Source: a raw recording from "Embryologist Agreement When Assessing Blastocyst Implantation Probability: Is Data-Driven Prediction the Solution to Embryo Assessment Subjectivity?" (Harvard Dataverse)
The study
Embryologists and a model graded time-lapse videos of human IVF embryos for implantation probability; three embryologists also gave Gardner scores. The deposit holds 143 such videos, one embryo each, with no treatment or control groups. This embryo's grades and outcome are not given here.

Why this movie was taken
It is one of the recordings collected for that grading, not chosen for a particular event. One living human embryo lies in a round microwell of a time-lapse incubator (EmbryoScope-type, inferred). Grey is label-free transmitted light at one focal plane, with no fluorescent marker; the large ring is the well wall. 470 frames, about 15.1 min apart (slightly uneven), run from 0.6 to 118.6 h on the instrument's clock; zero is inferred to be insemination. Frame 100 = 25.5 h, 200 = 50.5 h, 300 = 75.5 h, 400 = 100.9 h. No stimulus is recorded; insemination method and culture conditions are unknown. Pixel size is unknown. The video was compressed, shrunk to 360 px, contrast-adjusted and not registered; corner labels are blanked and an embryo-free end was cut. Abrupt whole-field shifts in position, focus or brightness are probably from handling or the instrument.

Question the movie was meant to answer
How does this embryo's appearance change over the recording, when do any changes occur, and what could an observer use to grade it?

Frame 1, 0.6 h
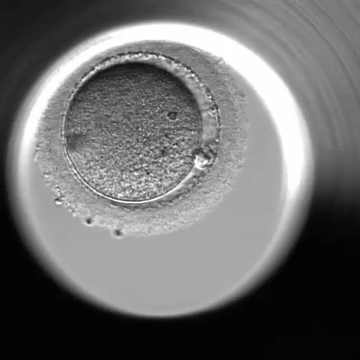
The system is a single human egg, probably just fertilised, enclosed in its zona pellucida, the glycoprotein coat that will hold the blastomeres together until hatching. In human embryos generally, sperm entry sets off calcium oscillations that release the egg from metaphase II. It extrudes a second polar body, forms two pronuclei, and then cleaves without growing, using maternal stores until the embryonic genome takes over around the 4- to 8-cell stage. Compaction and a fluid-filled blastocyst normally follow by day 5. The recording tests whether, and how punctually and evenly, this embryo passes those steps, which is what graders judge.

At 0.6 h the egg is one intact, round cell with finely granular cytoplasm and no visible pronuclei, as expected this early. A refractile, irregular clump in the perivitelline space is most likely the first polar body, perhaps fragmenting, which would mark a mature egg; a second is not resolved. The perivitelline space is wide on one side and holds granular material. The zona is thick, with only scraps of probable cumulus cells on its surface, so the egg was already stripped, which suggests ICSI but does not prove it. A small round cytoplasmic inclusion may be a vacuole or refractile body.

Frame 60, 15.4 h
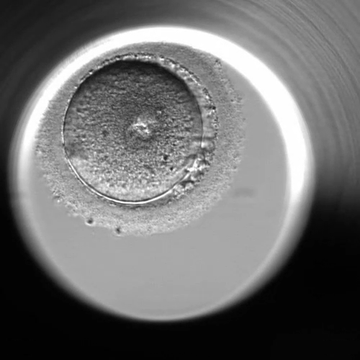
The egg has very probably been activated, finishing meiosis and then building a pronuclear region. Between 3.1 and 3.4 h, within one frame interval, a second refractile body appears at the cortex a short way from the original clump, and the cortex between them flattens over the next few hours. This fits second polar body extrusion, in which the meiotic spindle discards one set of maternal chromatids; its sudden appearance at a separate site makes a shifting fragment of the first body a weaker explanation.

From about 7–8 h a faint pale area forms near the cell centre, enlarges by 12.9 h and is sharper by 15.4 h, ringed by darker granular cytoplasm. In human zygotes, sperm-derived microtubules bring the pronuclei together and draw organelles inward, which probably explains this ring and the smoother rim now showing along parts of the cortex. Separate pronuclear outlines and nucleoli are not resolved, so normal two-pronuclear fertilisation cannot be confirmed. The small round inclusion fades after 5.6 h, either dispersing or leaving focus. The cell has not cleaved.

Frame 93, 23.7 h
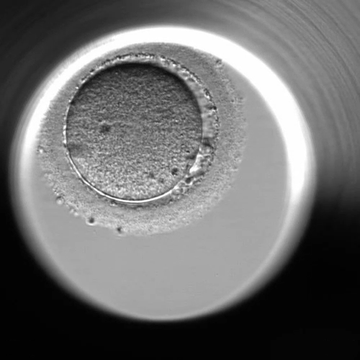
The zygote has entered its first mitosis: its pronuclear envelopes broke down between 21.7 and 21.9 h. From 16.7 to 21.7 h the central pale area resolved into what look like two abutting round compartments with a refractile border between them, most likely the apposed maternal and paternal pronuclei. This revises the earlier caution and makes two-pronuclear fertilisation probable, although another pronucleus could lie out of focus.

By 21.9 h both outlines and the dark surrounding ring are gone and the cytoplasm is evenly granular. In human zygotes CDK1–cyclin B disassembles the lamina and the microtubules reorganise into a spindle, which probably released the clustered organelles; the spindle itself is not visible. At 23.7 h the cell is slightly smaller and rounder and has pulled off the zona on one side, consistent with mitotic rounding, and no furrow has formed. This pronuclear fading time is within the usual human range. A small inclusion that is clear by 19.7 h outlasts the pronuclei, so it is not one of them.

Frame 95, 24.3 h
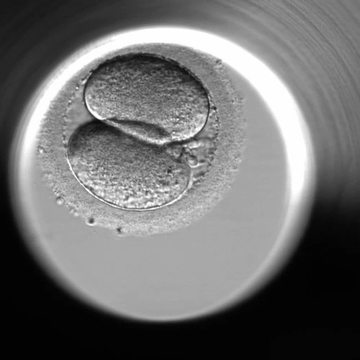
The zygote has completed, or nearly completed, its first cleavage, dividing into two blastomeres. At 24.0 h it is elongated, with flattened or indented flanks and the deeper dent beside the polar-body clump; by 24.3 h a boundary crosses the whole cell, so visible furrowing took about half an hour or less. In animal cells generally, the anaphase spindle activates RhoA at the equator, and an actomyosin ring pulls the membrane in; that ring and the chromosomes are not visible here. A lens-shaped zone between the daughters is probably a gap or overlapping curved membranes, and a remaining cytoplasmic bridge cannot be excluded.

The furrow meets the polar-body clump, as expected of a roughly meridional division. The daughters are similar in size, with no third cell and little obvious new fragmentation, although small bodies at the furrow could include some. Division about 2–3 h after pronuclear fading is timely, and evenness favours a good grade, but neither shows that chromosomes segregated correctly.

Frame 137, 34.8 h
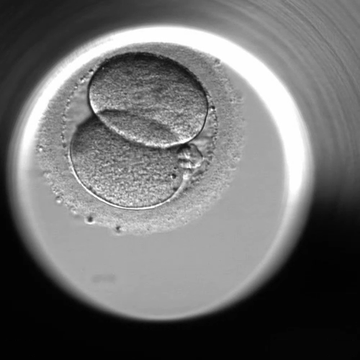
The two blastomeres have spent about ten hours in the second cell cycle and have now entered mitosis nearly together. After cleavage they relaxed and spread against each other by 26.0 h. The lens-shaped zone at their contact then broadened and filled with granular texture, so it is better read as overlapping cells than a gap.

A pale area appeared centrally in each cell, clearest in one at 29.5–31.3 h, and by 32.5–33.3 h each held one round, mottled area containing several small dark bodies. These are most likely interphase nuclei with nucleoli, one in focus per cell; further nuclei out of focus cannot be excluded. Meanwhile, granules left a clear zone along parts of the cortex.

The nucleus of the cell farther from the polar-body clump is lost by 33.5 h. Its sister's first becomes a smooth pale disc and then disappears by 33.8 h. The cytoplasm becomes evenly granular and the contact edge sharpens. This repeats the pattern at pronuclear breakdown, and losing both nuclei about 15 minutes apart fits near-synchronous envelope breakdown better than a focus change. By 34.8 h neither cell has furrowed. The even pair without obvious new fragments still favours a good grade.

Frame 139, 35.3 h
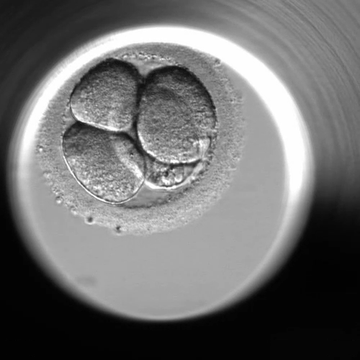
Both blastomeres have gone through the second cleavage almost together, so the embryo now probably has four cells. This supports the earlier reading that both had entered mitosis by 34.8 h. The cell farther from the polar-body clump led: at 35.1 h it was indented on opposite flanks while its sister was still uncut, and by 35.3 h a full boundary separates its two daughters.

The sister has since narrowed to a smaller cell. A smooth, convex profile beside it, under the polar-body material, is most likely the fourth blastomere, partly hidden by an overlying cell. A curved edge seen through that cell fits this overlap, but an unfinished furrow or a large fragment is not excluded.

The crossed, partly stacked layout suggests differently oriented spindles and a roughly tetrahedral arrangement. A second cycle of about 11 h and near-synchronous divisions within roughly half an hour favour a good grade. Evenness cannot be judged while one cell is hidden, and no extensive new fragmentation is evident.

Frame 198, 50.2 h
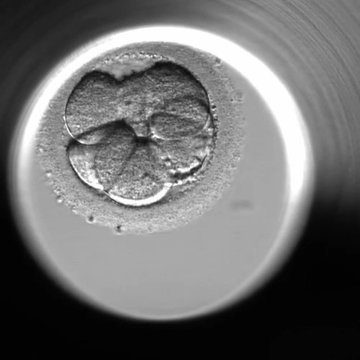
After about 13 h at the four-cell stage, the embryo goes through its third cleavage round, cell by cell, from 48.7 h. Before that, the blastomeres spread against one another and kept a stable layout. Curved edges seen through two of them, with the smooth profile under the polar-body material, fit one partly hidden fourth cell, strengthening the earlier count.

Pale central areas in two cells at 37.8 h are probably interphase nuclei. One upper cell shows a round nucleus with probable nucleolar bodies at 45.1 h; it shifts toward a cell contact and remains a pale disc until 48.4 h, then fades by 48.9 h, consistent with envelope breakdown.

Meanwhile its neighbours divide: new boundaries and a smaller, rough-surfaced cell appear beside the polar-body side between 48.7 and 48.9 h, and the lower cell is split in two by 49.2 h. At least six cells are then likely. The upper region, where that nucleus was lost, stays uncut until 49.9 h, but by 50.2 h a ragged cleft indents it, probably an active furrow about 1.3 h after nuclear loss. Timely, clustered divisions favour a good grade, but unequal-looking profiles could reflect overlap or fragments. Human embryos generally activate their genome around now, which is not visible here.

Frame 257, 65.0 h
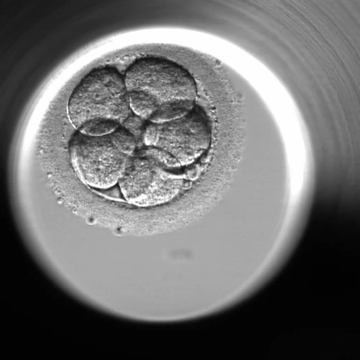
The embryo has completed its third cleavage round and paused at what is probably the eight-cell stage. Between 50.2 and 52.7 h the ragged cleft became a smooth boundary between two rounded cells, confirming that it was an active furrow, and a full round blastomere became distinct beside the polar-body material. Five large cells now ring the focal plane, with deeper profiles at the centre and under the lower cells. Seven or eight cells are likely, but overlap prevents an exact count.

From 52.7 to 65.0 h I see no clear new division. One upper cell shows a probable nucleus with a nucleolar body at 57.5–60.0 h, marking interphase; its loss by 62.5 h could be mitotic entry or focus. By 65.0 h the cells look rounder and their outlines remain sharp, so compaction, which relies on E-cadherin adhesion and cortical tension, has not begun visibly. Similar large cells and only a few small bodies, fragments or polar-body remnants, favour a good grade.

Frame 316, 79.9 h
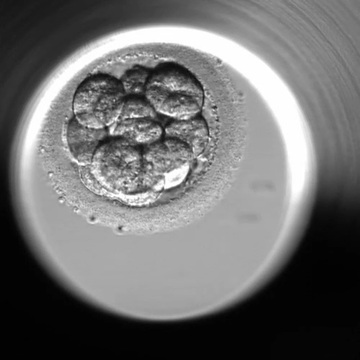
The embryo has resumed cleaving and passed through most of its fourth round in about three and a half hours, after roughly 19–20 h with no clear division since the third. From 65.0 to 70.0 h the large blastomeres stay uncut, some becoming rounder, so the nuclear outline lost at 62.5 h was more likely a focus change than mitotic entry. The lower blastomeres give way to smaller overlapping cells between about 70.3 and 71.6 h, and one upper cell is replaced by smaller ones by 72.6 h. The other large upper cell is last: it is whole at 73.1 h and crossed by a boundary by 73.3 h.

At least ten profiles are visible and about 12–16 cells are likely. The small body that appears between the upper cells soon afterwards could be a daughter or a fragment. The long pause fits the lengthened cycle that accompanies genome activation in human embryos.

By 79.9 h the two lower cells share a flattened contact and the mass has drawn in from parts of the zona, perhaps early adhesion, but most outlines remain sharp, so compaction is not established. The timing is acceptable, while the uneven profiles make grading by symmetry less certain.

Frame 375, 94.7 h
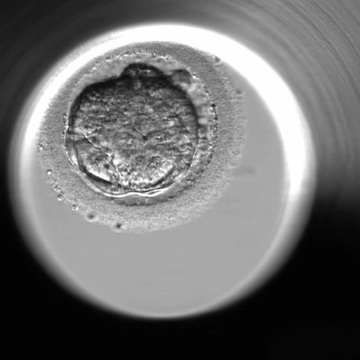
The embryo has compacted into a morula within about 7 h. Adhesion spread from the centre and lower cells, whose boundaries were largely lost by 82.4 h while the upper and flank cells still bulged; by 87.2 h almost all had joined. This supports reading the flattened contact at 79.9 h as early adhesion. In human embryos, rising actomyosin tension at the cell–medium surface, with E-cadherin holding contacts together, drives this, preparing cells for outer and inner fates. The blastomeres remain separate cells, although their borders are now hard to see.

From 87.2 to 94.7 h the mass rounds up and tightens, widening the perivitelline space. Cell-sized lobes bulge from it and are mostly taken back. One on the lower side stands out at 89.2–89.7 h and then flattens into a thin crescent against the mass, probably a spreading outer cell. A larger one on the flank bulges from 90.9 h and is drawn in by 92.7 h, as expected of mitotic rounding or a contractile bulge rather than a fragment. Smaller bodies remain on the upper side at 94.7 h and could be excluded cells or fragments. New internal lines are visible, but no cavity is established. Timely, nearly complete compaction favours a good grade; lasting exclusion would lower it.

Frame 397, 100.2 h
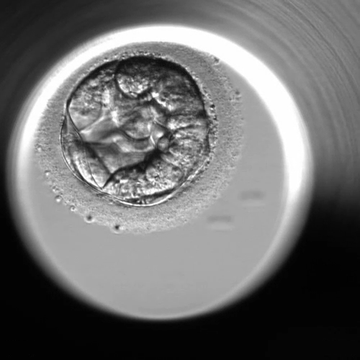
The morula has started to cavitate and is becoming an early blastocyst. A small clear pocket appears at 96.5 h, off-centre beside the flattened outer cells. By 98.5–99.2 h it is an angular cavity crossed by thin cell strands, and by 100.2 h it takes up much of the focal plane. In mammalian embryos, outer cells seal with tight junctions and pump sodium inward through basolateral Na⁺/K⁺-ATPase. Water follows and separates cell contacts, which probably explains the pointed corners and stretched bridges here.

The embryo now nearly fills the zona, consistent with fluid gain, but I see no clear zona thinning. Large lobes that bulge at 96.5 h are drawn back in by 97.5 h, suggesting transient mitotic rounding or contractile deformation and weakening the concern about lasting exclusion.

The lower-side crescent now lines the cavity, supporting its reading as early trophectoderm. The inner cell mass is not yet identifiable. Cavitation at about 96 h is timely and favours a good grade.

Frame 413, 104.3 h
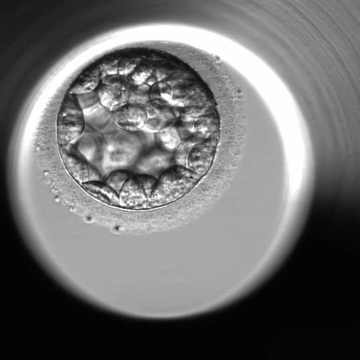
The early blastocyst expands its cavity, briefly collapses in part, and refills, while its cells become smaller and more distinct. The bridges crossing the cavity at 100.2 h are mostly gone by 101.5 h, probably because contacts broke or cells retracted as fluid gathered. Then, between 102.0 and 102.3 h, the embryo shrinks by about 7% in diameter, roughly a fifth of its volume if near-spherical, and its upper and side walls pull off the zona. A loss this fast points to a leak through immature junctions or a contraction; the frames do not separate them. In clinical work, volume losses below half are classed as contractions rather than collapses (PMC6993169).

The embryo is back against the zona by about 103.5 h, so the outer epithelium resealed or relaxed and kept pumping. By 104.3 h it is round, nearly a tenth wider than at 100.2 h, and the zona looks modestly thinner.

The large upper lobes give way to several smaller cells between 101.5 and 103.5 h, spanning the shrinkage, which suggests division, although focus may contribute. Domed cells line the lower wall, and polygonal outlines across the cavity are probably trophectoderm seen face-on. Rounded cells hanging into the cavity could include the inner cell mass, but are not yet a definite mass. A cavity around half the embryo suggests Gardner stage 2, approaching 3.

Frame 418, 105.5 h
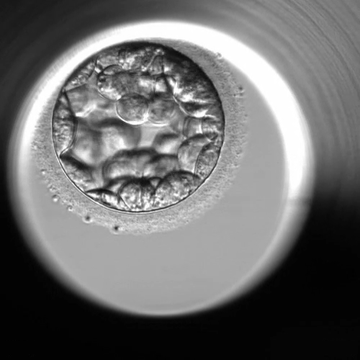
The blastocyst is still pumping in fluid faster than it loses it: over 1.2 h it widens steadily by about 6%, with no visible collapse, so its volume has risen by perhaps a fifth if it stays spherical. The zona looks slightly thinner, consistent with pressure from within, and the trophectoderm is holding its seal.

The rounded cells hanging into the cavity draw into a more coherent group. Two share a clear flattened contact by 105.3 h, and the cells above them merge into a continuous cluster against the upper wall. This is now a plausible inner cell mass, although it remains loose and its identity cannot be confirmed without markers.

Across the cavity, a broad face-on cell gives way between 105.0 and 105.5 h to a smaller profile and domed, lobed profiles nearer the lower wall. A trophectoderm division could explain this, but rearrangement or a focal shift as the embryo expands is equally possible. The embryo is nearing Gardner stage 3.

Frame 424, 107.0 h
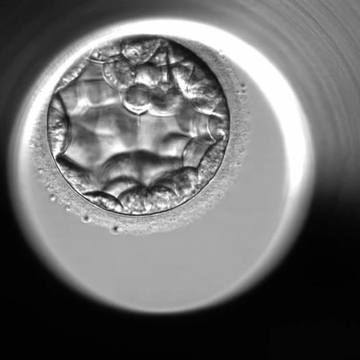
The blastocyst keeps inflating at about the same pace. It widens by another 6% or so in 1.5 h without collapsing, while the outer edge of the zona barely moves, so the coat has thinned by roughly a seventh. This supports a sealed, pumping trophectoderm pressing on an elastic shell.

The epithelium is spreading to cover the larger surface: the domed cells along the lower wall become lower and broader by 107.0 h, and side-wall cells meet at sharper corners, consistent with stretch between anchored junctions.

The inner cluster is carried outward with the upper wall and tightens slightly, strengthening its reading as inner cell mass. From 106.3 h its lowest cells come to a point, from which a thin line runs into the cavity. This is probably a cytoplasmic strand left under tension as the cavity widens, or a newly extended one; a face-on trophectoderm border behind it could look similar. Cavity size now fits Gardner stage 3, with the thinning zona pointing toward 4.

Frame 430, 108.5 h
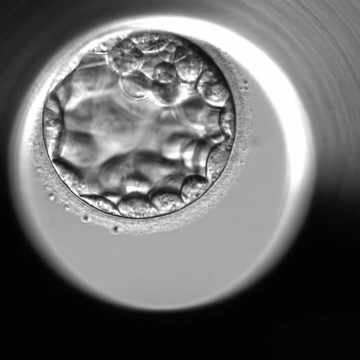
The blastocyst is still taking in fluid: it widens by another 5% or so in 1.5 h without collapsing, while the zona's outer edge barely moves. The coat has therefore thinned by about another seventh, bringing the embryo closer to Gardner stage 4.

The thread from the inner cluster still runs across the cavity at 107.8–108.0 h, now thinner and carrying a small bead, while the pointed cell above it has rounded. That favours a cytoplasmic strand over a trophectoderm border; in human blastocysts such strings run between inner cell mass and mural trophectoderm (PMC9366165). It is faint by 108.3 h and not visible at 108.5 h. Leaving focus is as likely as breaking, since the strand is at the limit of what one plane can show.

The cluster's cells become rounder and more separately outlined and sit closer to the upper wall, so it is looser than the tightening I described earlier. Cells along the adjacent wall also round up, and one lower-wall cell domes from 107.3 h, qualifying the simple spreading noted before. Mitotic rounding or changing adhesion could explain these shapes, but no division is clearly seen. A loose inner cell mass would lower that part of the Gardner score.

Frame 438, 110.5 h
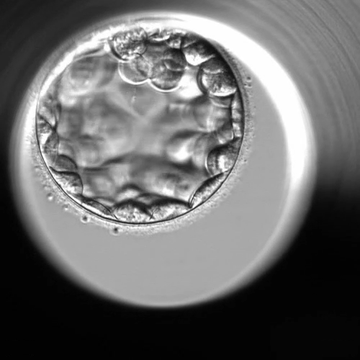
The blastocyst is still inflating without collapse, widening by about 6–7% in two hours, so its seal and fluid pumping continue. The zona's outer edge hardly moves and the coat loses perhaps another quarter of its thickness, making early Gardner stage 4 reasonable; there is no sign of hatching.

The trophectoderm is reshaping cell by cell. A domed cell low on one side wall flattens from 109.3 h into a long wedge, while its neighbour higher up rounds into a dome by 110.3 h. On the opposite wall, one bulge is replaced by two adjoining profiles, possibly a division, though overlap or focus could explain it. Local stretching and mitotic rounding probably coexist.

The inner cluster shortens against the wall as its small round cell drops among its neighbours, but its cells stay separately outlined, so it is still loose. The beaded thread below it is back in view at 108.8 h, one frame after it was lost, and persists to 110.5 h, so it had most likely left focus. It now ends at its bead and can no longer be followed across the cavity; the far end may have detached as the cavity widened, or may simply be out of the plane.

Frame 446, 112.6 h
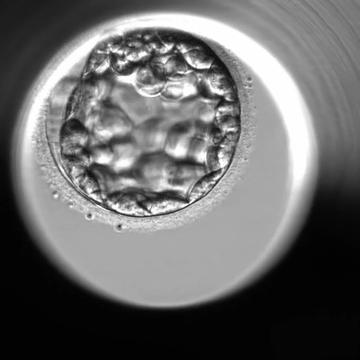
The blastocyst has partly collapsed, ending its long inflation: it barely widens between 110.5 and 112.3 h, then within about 15 minutes loses roughly a quarter of its volume, if near-spherical. The trophectoderm separates from the zona along one side wall but stays close to it elsewhere, and its cells thicken and crowd. The zona recoils slightly inward and thickens, showing that part of its earlier thinning was elastic stretch.

Such speed points to fluid leaking out between cells, far faster than pumping could replace it. In mouse blastocysts, pressure can open junctions weakened by mitosis; actomyosin contraction could contribute here. Neither a rupture site nor a hatching breach is visible.

The cavity persists. The inner cluster shifts along the upper wall by 112.3 h, and the collapse then crowds it, so its apparent tightness is not necessarily compaction. Gardner grading is best judged after re-expansion; some clinical studies associate collapse with lower implantation.

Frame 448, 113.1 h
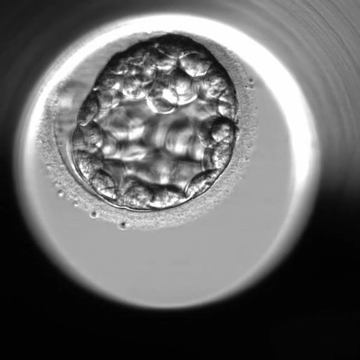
The blastocyst briefly recovers and then collapses again, more deeply, so fluid loss comes in at least two steps. By 112.8 h the detached side wall is back against the zona and the embryo has regained perhaps 5–10% of its volume. By 113.1 h it has lost roughly a quarter, if near-spherical, and a wide space separates the trophectoderm from the zona beside the inner cluster.

The rapid partial recovery suggests that the first leak resealed while ion pumping continued, although relaxation of a contraction could have helped. The second loss implies that the seal failed again or that the epithelium contracted; no rupture site or breach in the zona is visible.

With less wall tension, the trophectoderm cells shorten and round into separate domes, and the zona recoils and thickens a little. The inner cells are carried inward and crowded, so the cluster looks larger without evidence of growth. The cavity persists and most cells look intact, making recovery plausible.

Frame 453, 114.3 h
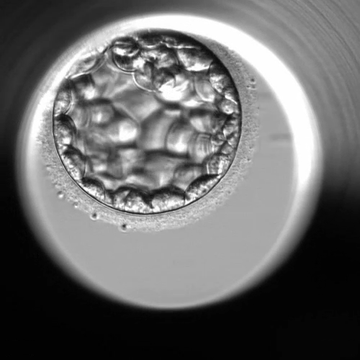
The blastocyst is re-expanding: it regains about a third of its volume in 1.2 h, if near-spherical, with no further collapse, although it probably remains below its earlier peak. The trophectoderm must therefore have resealed, and ion pumping again draws water inward. The space beside the inner cluster narrows by 113.3 h and closes by about 113.8 h. Refilling then slows, perhaps because the zona begins to resist. The early rate exceeds that of the steady inflation before collapse, which suggests low back-pressure and perhaps relaxation of contracted cells.

As tension returns, the crowded wall cells beside the cluster spread into a thin, wedge-shaped layer, and polygonal trophectoderm outlines reappear across the cavity. One rounded side-wall cell gives way to smaller profiles after 113.3 h, possibly by division, though flattening or focus could explain it.

The inner cluster separates from this wall into a narrower group of rounded, distinct cells. Its tighter look was therefore mainly crowding, and it is still a loose probable inner cell mass. Recovery favours viability.

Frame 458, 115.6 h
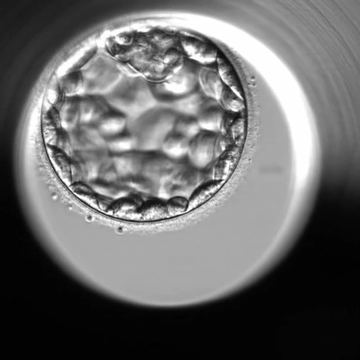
The blastocyst is refilling steadily without another leak: it widens by about 8–9% in 1.3 h, a volume gain of roughly a quarter if near-spherical. The zona's outer edge moves little while the coat loses about 30% of its thickness, so the resealed trophectoderm is again stretching it. This is close to the pace at which the previous refilling had settled, so the zona is not yet visibly halting it. Gardner stage 4 fits, with no sign of hatching.

The inner cluster now tightens. A rounded cell hanging from it at 114.6 h is drawn back, and by 115.6 h the cells share one smooth outline with indistinct borders. Because this happens while the cavity enlarges, crowding is an unlikely cause; stronger adhesion and surface tension are probable, although focus could contribute. This strengthens its identity as inner cell mass and replaces the "loose" reading.

Two face-on trophectoderm cells probably divide: one domed cell breaks up into smaller profiles around 115.1 h, and another becomes two between 115.3 and 115.6 h. Wall cells elsewhere lengthen and thin. These changes favour a better grade.

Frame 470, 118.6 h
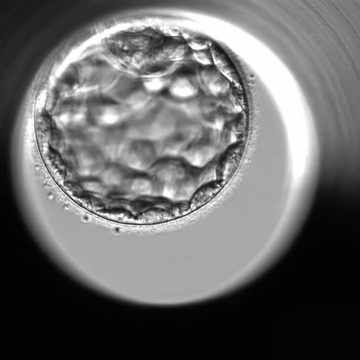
The blastocyst ends the recording expanded but no longer growing. It widens by only another 3–4% until about 116.2 h, then stays level to 118.6 h. Its width at this plateau matches the one reached just before the collapse at 112.6 h, so the same balance of pumping against leakage, contraction or zona resistance has probably been restored. No abrupt collapse recurs. The zona is thin but unbroken, so Gardner stage 4 still fits.

The trophectoderm keeps adding cells: one domed, face-on cell beside the inner cluster becomes indented around 117.1–117.6 h and is replaced by two by 118.1 h, which persist. This is probably a division. Wall cells now form a continuous, low lining.

The probable inner cell mass remodels. A rounded lobe stands out beneath a thin, smooth outer contour at 117.1–117.6 h, then breaks into smaller profiles, and by 118.6 h the mass is a flatter lens. Division or focus could explain this; the contour could be a covering cell, but primitive endoderm cannot be identified without markers. Cohesion and recovery favour a good grade, while the two-step collapse qualifies it; implantation remains unknown.

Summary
The embryo divides a large egg into smaller cells, then seals and inflates an epithelium inside its zona. A probable second polar body appeared at 3.1–3.4 h. Two probable pronuclei appeared by 16.7–21.0 h and vanished at 21.7–21.9 h. Cleavage followed at 24.0–24.3 h to two cells and around 35.1–35.3 h to probably four. A third round at about 48.7–50.7 h gave seven or eight cells; a fourth, mostly from 70.3 to 73.6 h, gave perhaps 12–16. Adhesion then drew nearly all cells into a morula by 87.2 h.

A cavity appeared at 96.5 h. In mammalian embryos, sodium pumping and tight junctions drive and retain this fluid. The young blastocyst lost about a fifth of its volume between 102.0 and 102.3 h and recovered by 103.5 h. It then stretched its trophectoderm and thinned its zona until about 112 h, partly collapsed by 112.6 h, briefly recovered, collapsed again at 113.1 h to roughly half its peak volume, and refilled. A probable inner cell mass became cohesive by 115.6 h. Growth levelled off after about 116.2 h, and the embryo had not hatched by 118.6 h.

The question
The movie answers clearly how appearance changes and when, but only partly how to grade the embryo. An observer could use the pronuclear fading time, the even first division, the near-synchronous second (35.3 h), limited fragmentation, nearly complete compaction, and cavitation by 96.5–100.2 h. Expansion fits early Gardner stage 4 by 110.5 h and stage 4 at 118.6 h, with a continuous trophectoderm and a fairly cohesive probable inner cell mass. These favour a good grade; the collapses qualify it, since a meta-analysis of retrospective studies links spontaneous collapse to fewer euploid embryos and pregnancies (PMC10546075). One focal plane leaves cell counts, nucleation and inner-cell number uncertain. Ploidy and implantation cannot be read from these frames.

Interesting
1. The blastocyst shrank abruptly three times, by about a fifth at 102.3 h and by roughly a quarter at 112.6 and 113.1 h, each within about 15 minutes, and refilled after each. Junctions may have leaked and resealed, perhaps near dividing trophectoderm cells, or the epithelium contracted. The volume losses are clear, the cause is not. Fluorescent dextran in the medium, with live junction, myosin and chromosome markers in research embryos, could separate these.

2. The zona thinned as the blastocyst inflated and recoiled slightly when it collapsed, and growth stalled at nearly the same width before the 112.6 h collapse and at the end. The zona may act as an elastic load that limits expansion. Recoil and the matching plateaus are fairly sure; the limit is a guess. Measuring cavity pressure and zona stiffness, or opening the zona, would test it.

3. The probable inner cell mass looked loose at 110.5 h but cohesive at 115.6 h, during re-expansion. Adhesion or surface tension may have risen, perhaps during lineage sorting. I am moderately sure of the shape change, though focus could contribute. Three-dimensional imaging with E-cadherin, NANOG and GATA4 staining in staged embryos would help, as would regrading at several times.

